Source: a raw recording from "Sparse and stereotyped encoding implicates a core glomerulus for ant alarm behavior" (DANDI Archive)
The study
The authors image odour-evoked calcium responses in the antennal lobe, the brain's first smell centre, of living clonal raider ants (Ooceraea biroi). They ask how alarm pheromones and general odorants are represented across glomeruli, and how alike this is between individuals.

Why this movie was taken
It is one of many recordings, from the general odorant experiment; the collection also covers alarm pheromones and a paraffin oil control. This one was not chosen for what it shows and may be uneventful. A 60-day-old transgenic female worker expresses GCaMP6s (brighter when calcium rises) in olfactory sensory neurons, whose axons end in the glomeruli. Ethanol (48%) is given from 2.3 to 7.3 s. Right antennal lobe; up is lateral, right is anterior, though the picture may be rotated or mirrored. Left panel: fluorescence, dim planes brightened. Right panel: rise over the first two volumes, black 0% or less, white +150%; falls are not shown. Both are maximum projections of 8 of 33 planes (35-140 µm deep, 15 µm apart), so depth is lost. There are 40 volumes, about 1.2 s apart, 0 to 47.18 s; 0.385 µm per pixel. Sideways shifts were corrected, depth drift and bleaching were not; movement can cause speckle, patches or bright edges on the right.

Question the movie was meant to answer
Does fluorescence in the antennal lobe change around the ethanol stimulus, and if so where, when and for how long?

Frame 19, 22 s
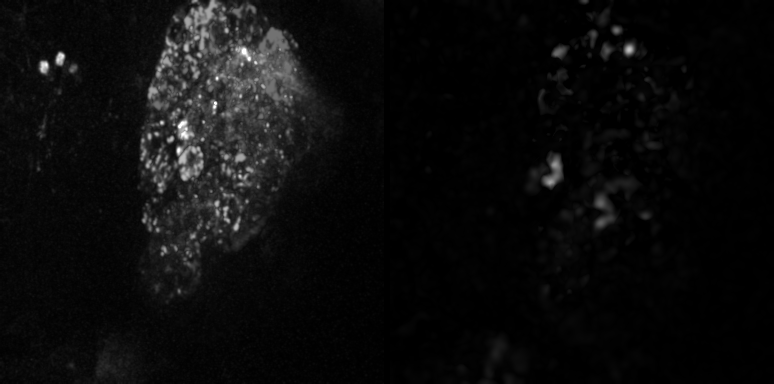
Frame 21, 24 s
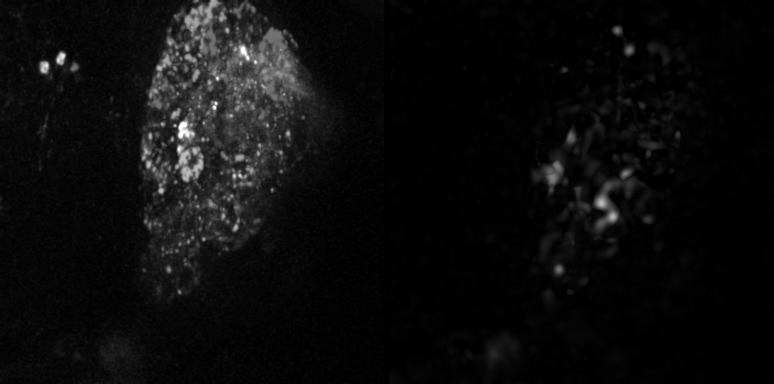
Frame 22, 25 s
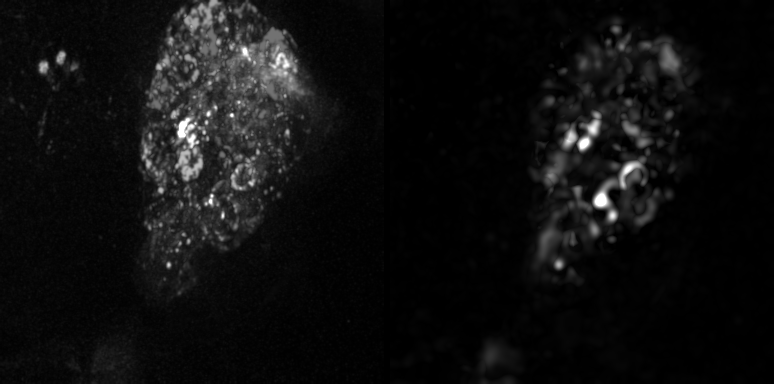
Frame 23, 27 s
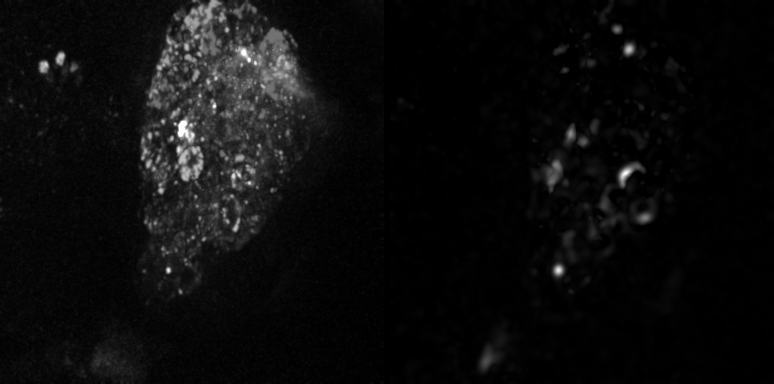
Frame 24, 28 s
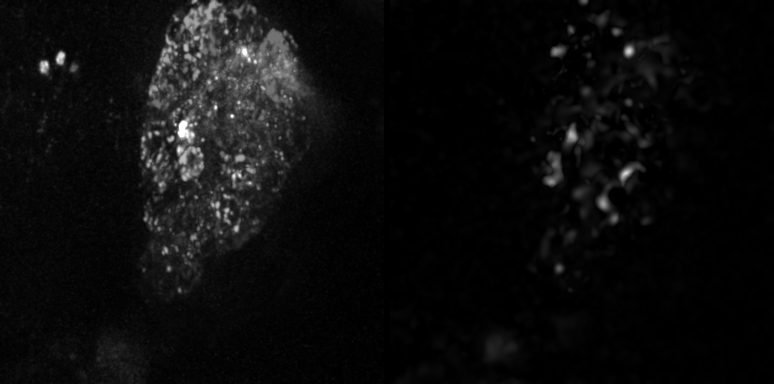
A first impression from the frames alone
A neighbouring group of sensory terminals switches on 12-13 s after the odour ended and stays bright for more than 20 s. Seen: the site is near baseline at 17 s, rises at 19 s, is strong at 21 s (about 70%), and is a compact patch at 30, 33 and 35 s. It declines to about 35% at 40-41 s and about 25% at 47 s. It survives volumes in which the medial arc and the spots lateral to the lobed glomerulus vanish (30, 33, 40, 41 s), and grains emerge there in resting fluorescence. Known: GCaMP6s usually releases calcium within seconds, so a plateau of 12 s or more needs continued calcium entry or a lasting change of position. Inference: sustained late firing of one receptor class (odour-off activity, lingering ethanol, a humidity or mechanical input, or spontaneous activity), or slow depth drift bringing a brighter glomerulus into its plane. The first return falls within the first strong displacement, so drift remains a serious rival.

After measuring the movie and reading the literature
One glomerulus lights up late, after ethanol ended
In one recording of one ant, a small cluster of smell-nerve endings roughly doubled in brightness about 11 to 12 seconds after an ethanol puff ended and stayed raised for over 25 seconds, but it did not do so in a second ethanol recording of the same ant.

First, the limits. This is one event, at one site, in one ant, absent from that ant's second ethanol trial. The decisive test, summing light over all 33 planes, cannot be run: the movie is a maximum projection of 8 planes 15 µm apart, and such a projection could turn a small lasting depth shift into an apparent switch-on. No odourless trial was available.

Each glomerulus gathers the axons of one kind of smell neuron. Ethanol, given from 2.3 to 7.3 s, first lit a small posterior patch (60% near 8.5 s). A second patch, about 6 µm anterior, is quiet until 17 s, reaches 75% at 20.6 s, stays at about 37-78% until 44 s and is still at 25% at 47 s. Raw fluorescence agrees: it varies by 8% before onset and is at least 42% above baseline in 24 of 24 later volumes. The observation is confirmed.

Calcium or movement? The rise accompanies the first strong displacement, at 18.1 s. Yet at 20.6 s the tissue 5-8 µm from the site matches a pre-onset volume at 0.96, the ordinary level, while the site has doubled. It remains the strongest gain in the lobe at frames 18, 26 and 35, and stays bright when the movement-linked arc vanishes. Against this, components of the surrounding tissue predict 65-69% of its trace in cross-validation and 80% of a plain step, so some lasting change elsewhere began at about the same time. A spot just south and a cluster to the northeast also rose, and the late grain pattern resembles frames 8-14 (0.62) better than frames 1-3 (0.19). I put local calcium at about 70% and lasting local depth shift at about 27%.

The trigger is untested. In the same ant's ethanol repeat the matching body stayed at or below about 15%; with 3-hexanone it was silent until a weak late rise at its edge. A fixed ethanol-off response is thus disfavoured. Late patches occur elsewhere in three of five other movies, some perhaps drift. Spontaneous, movement-linked or other uncontrolled activity remains.

The source paper could not be read. The group's later paper maps frames 9-14 and requires two trials, so it would miss this. The nearest known result is off and prolonged calcium responses in fly sensory axons (PMC5960692); slow spontaneous events are reported in pupae of this ant. What remains new is only the delay and duration of one unrepeated event. The raw stack and this ant's paraffin-oil trials, if any, would settle it.

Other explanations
1) Lasting local depth shift bringing a brighter glomerulus into a sampled plane: about 27%. For: the four points above; the neighbouring cluster and arc flicker with displacement (r 0.66-0.79 with dissimilarity; site 0.49). Against: the tissue immediately around the site is back in its pre-onset state at frame 18, when the site is near its brightest.
2) Ethanol-off or lingering ethanol response (a cause, if calcium): about 10%. For: one event after one puff, beside an early ethanol patch. Against: 0 of 1 ethanol repeat in the same ant, an 11-12 s delay.
3) Movement-evoked sensory activity (a cause, if calcium): about 20%. For: timing with frame 16. Against: at the largest displacement, frame 22, the site does not rise (1.71, from 1.86).
4) Spontaneous or other uncontrolled activity (a cause, if calcium): about 40%. For: no repeat. Against: no odourless trial shows it.
5) Sideways shift of the early glomerulus: under 2%; both are visible together at 19.4 s and shift is under 1 px.
6) dF/F display artefact alone: under 2%; the rise is seen in fluorescence.

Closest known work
Nearest: PMC5960692 (opened, passages): Drosophila sensory axons in glomeruli show on, off and prolonged calcium responses, off a median 44% of response categories. Same compartment and readout; differs in species, 20 s recording, and responses tied to odour offset. Left as new here: only the long delay and duration, in one unrepeated event in an ant.
PMC13733831 (opened, abstract only): spontaneous slow calcium events in O. biroi sensory neurons with GCaMP6s. Same species and indicator; pupae, not adults.
PMC2841603 (opened, passages): Camponotus projection neurons with slow returns and prolonged tonic parts; its discussion cites post-odour spontaneous glomerular activity in honeybee. Different neuron type, 1 s odour.
PMC6581506 (opened, passages): fly sensory-axon calcium sustained while odour continues; here the odour had ended.
PMC11265976 (opened, passages): same group and ant line, ethanol included; no such event in passages read.
PMC13066794 (not opened, abstract in search): persistent off responses in locust antennal lobe and mouse bulb.

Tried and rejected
Whole-lobe drift as the sole cause: not supported by ring similarity, but not excluded, because surrounding-tissue components predict 65-69% of the trace in cross-validation (first seen as 73% in-sample). They also predict 80% of a plain step, so this regression cannot separate drift from any event that starts near frame 17. Positive control for similarity: it drops clearly at visibly displaced volumes (frame 22, rest of lobe 0.61-0.65). Sideways shift: rejected, under 1 px. Ethanol-locked response: disfavoured by 0 of 1 repeat. Late-patch census: two in the main movie (the site, 258 px, 21 volumes, and the NE cluster, 43 px, 8 volumes); one in rec_15994542 (80 px), one in rec_15994377 (21 px), three in rec_15991440; none in rec_15998601 or rec_15999591. A stricter scan gives 1.43 at this site and also 1.43 at one site in rec_15991440, so persistence is not unique to it; those other patches were not tested for drift.

